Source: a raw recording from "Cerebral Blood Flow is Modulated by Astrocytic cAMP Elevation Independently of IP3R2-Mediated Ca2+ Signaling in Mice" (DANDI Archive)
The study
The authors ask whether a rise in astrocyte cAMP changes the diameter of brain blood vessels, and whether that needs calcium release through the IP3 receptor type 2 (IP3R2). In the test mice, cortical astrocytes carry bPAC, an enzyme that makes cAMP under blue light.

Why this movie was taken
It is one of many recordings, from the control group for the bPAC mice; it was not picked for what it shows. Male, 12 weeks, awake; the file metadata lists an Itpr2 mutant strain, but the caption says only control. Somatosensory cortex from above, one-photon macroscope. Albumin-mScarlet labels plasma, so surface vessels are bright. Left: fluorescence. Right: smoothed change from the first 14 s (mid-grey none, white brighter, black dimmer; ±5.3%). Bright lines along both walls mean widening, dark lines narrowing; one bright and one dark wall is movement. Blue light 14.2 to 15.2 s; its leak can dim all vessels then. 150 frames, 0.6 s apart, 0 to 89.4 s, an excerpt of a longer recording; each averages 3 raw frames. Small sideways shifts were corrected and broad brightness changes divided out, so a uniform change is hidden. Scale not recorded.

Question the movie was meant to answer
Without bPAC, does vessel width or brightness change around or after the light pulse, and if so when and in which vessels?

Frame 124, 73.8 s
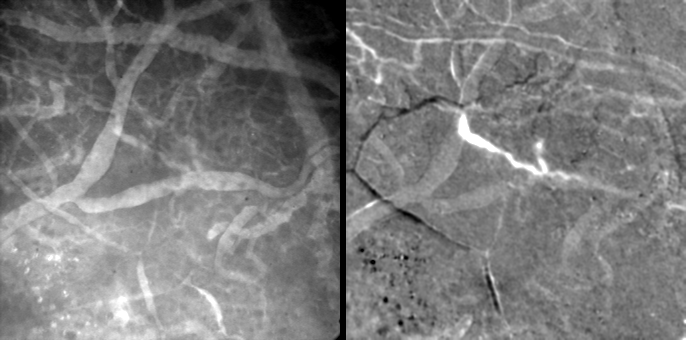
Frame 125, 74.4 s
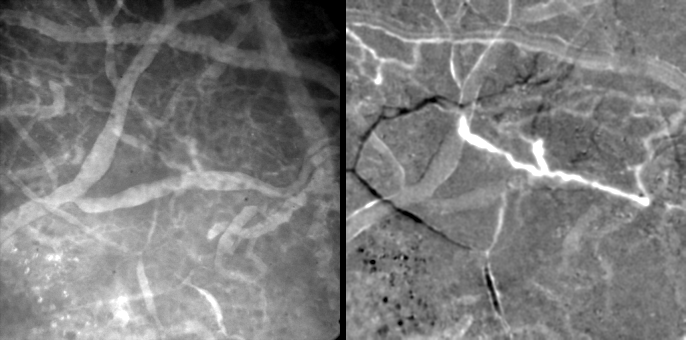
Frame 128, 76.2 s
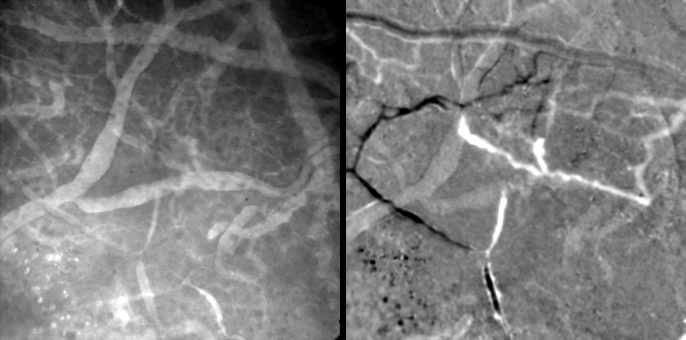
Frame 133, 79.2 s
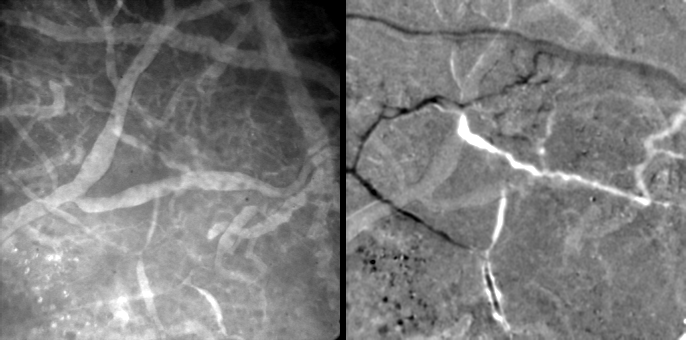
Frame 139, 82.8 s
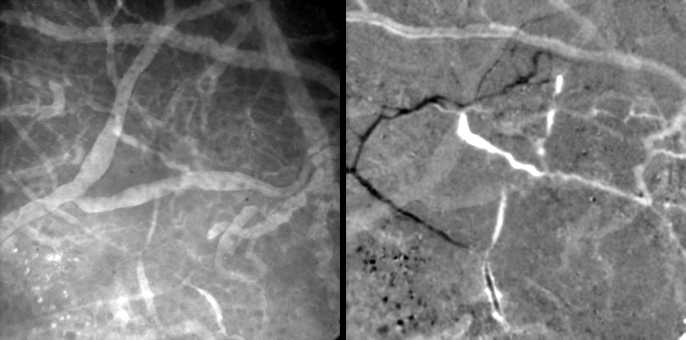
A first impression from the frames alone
Red cells and plasma appear to separate completely at one junction for about 10 s. From 73.8 s a dark stream runs along the arching line, past the trunk and into the upper dark branches. The vessel leaving the same junction below carries very bright plasma. In the close-ups from 74.4 to 84.0 s, a thin bright line lies along the lower side of the dark stream and leads toward the head of the bright vessel. This looks like a plasma layer drawn off along one wall. Unequal splitting of red cells at branch points is well known, but a nearly cell-free branch lasting about 10 s beside a cell-rich one is extreme. It offers an alternative to my venous-pressure reading: a flow divider may have shifted, so that a slow branch took only wall plasma. From 84.0 to 86.4 s the plasma retreats to the junction as the loops beyond it brighten, as if the stored plasma were returned. Two overlapping vessels that are not connected remain possible.

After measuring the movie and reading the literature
Plasma-bright vessel opens as neighbouring vessels darken
Once in one recording of a control mouse, a small surface vessel that had been invisible filled with plasma-bright contents for about 12 s while a vessel meeting it darkened without looking narrower, as if red cells and plasma were being shared out unequally, although red cells and depth were not measured.

Two things must come first. Depth, red-cell content and flow were not measured, so a true junction and true separation of red cells cannot be tested here. And the thin bright line that suggested plasma being drawn off along one wall mostly fails a check: compared with the frames just before the event, opposite lanes appear in only 2, 0 and 0 of 22 frames at three cross-sections, whereas the early baseline, in which the segment was itself partly dark, gives 20, 1 and 0.

What remains is one event in one movie. Blood plasma is labelled, so a bright vessel has more plasma in the light path. At 73.2 s a vessel that could not be made out before fills beside the left trunk and spreads far to the right. Its head is bright in 20 of 22 frames, and in 18 of those 22 an upper branch is dark at the same time. The arch leading to the junction dims by up to 6%, against a scatter of 0.2%, and loses over 40% of its contrast without looking narrower. The tissue does not shift enough to explain this.

Arch, shared segment and new vessel change together from frame to frame (0.80 and 0.72; 0.73 and 0.61 without the one large step), above the 99% chance level of 0.58. This favours a common supply, though a common pressure could do the same. The upper dark branch does not follow (0.15). Only the section farthest upstream of the three is skewed to its lower edge. The segment was already bright in 96 of 99 earlier frames, so its plasma was not drawn off by the event. Nor is the split complete: the new vessel's signal halves as its supply dims. The claim that stored plasma returned to the loops is not supported.

The account I prefer, at about 45%, is that a plasma-rich supply was redirected into a briefly opened outlet. Flattening of the arch with inflation of another vessel is a serious rival; dural vessels do constrict in running mice, but no behaviour was recorded. Crossing vessels are not excluded.

Averaging three raw frames could not create a vessel lasting 20 frames, but projection through depth could fake a junction, and the baseline choice did produce the bright line.

Other movies: 0 of 5 show the same event, though the automatic screens are too weak to show absence. One of 5, another mouse, shows a sac switching between bright and dark contents behind a moving front.

Nearest known work is the simulated all-or-nothing split (PMC4552763). New here is one reversible living example, not a principle. The source paper could not be read.

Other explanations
1. Plasma skimming into a low-flow branch after a shifted flow divider (the first reader): about 20%. For: outlet on the brighter side at x=93. Against: no wall line forms relative to frames 82-120; the segment was bright for about a minute before; the outlet was not a visible slow branch.
2. Pressure or tone change: the arch flattens while another vessel inflates, with no change in hematocrit: about 22%. For: unchanged width seen from above does not exclude thinning in depth; near-simultaneous dimming along the arch; dural vessels are reported to constrict as pial ones dilate (PMC4181491). Against: skewed profile at one section; arch and outlet change in the same direction within the event.
3. Unconnected crossing vessels: about 12%. For: no depth; opposite lanes not seen near the junction. Against: shared frame-to-frame changes beyond chance, though a common pressure could also give these; bright contents look continuous at the junction.
4. Motion, leak, display or processing artefact: about 1% for the opened vessel and the arch. For the bright lower line it is partly right: its sign comes from the choice of baseline.
5. Stored plasma returned to the loops: not supported; no clean mass balance, and the vertical vessel rises before the retreat.

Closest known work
Nearest: PMC4552763 (passages read): simulated arteriolar bifurcations with plasma only in the slow branch at a 6:1 flow ratio. Same: strongly unequal split at a branch. Differs: simulation, steady flow, no vessel opening. Left as new: one living example in a superficial vessel network of an awake mouse, lasting about 12 s and reversing; not the principle.
PMC7571285 (passages read): a skewed hematocrit profile reverses the split in microchannels; in vitro.
PMC5114676 (passages read): a dilated microchannel branch gains red cells; here the opened vessel looked plasma-rich.
PMC4181491 (opened): in awake mice most dural vessels constrict and pial ones dilate in locomotion; possible trigger, no hematocrit.
PMC11931294 (passages read): meningeal and draining veins lose hemoglobin at locomotion onset; no plasma streams.
PMC6750893, PMC4065105: search results only, not opened.

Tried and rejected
My own earlier reading, two clear lanes of opposite sign along the shared segment: withdrawn except at x=93, and even there mainly relative to early frames. Motion as cause: shifts too small. Narrowing as cause of dimming: width did not fall, but flattening in depth is untested. Mass balance: inconclusive. Fits on the lower-left arm: one no change, one invalid. Automatic screens in other movies: failed or weak on the known case. Raw correlations: high by chance in a step-like event (95% of |r| at 0.81), so only differences are used.
Data preparation: three-frame averaging (0.6 s) cannot make a vessel visible for 20 frames, but can hide fast alternation or front speed; the broad-brightness division can leave shallow opposite halos (background r about -0.6 with the head, under 1% in size) yet not narrow vessel-shaped changes of 5-17%; the projection through depth can overlay unconnected vessels and is not excluded; the baseline choice did produce the bright-line sign; the excerpt ends at 89.4 s, so repeats are unknown.

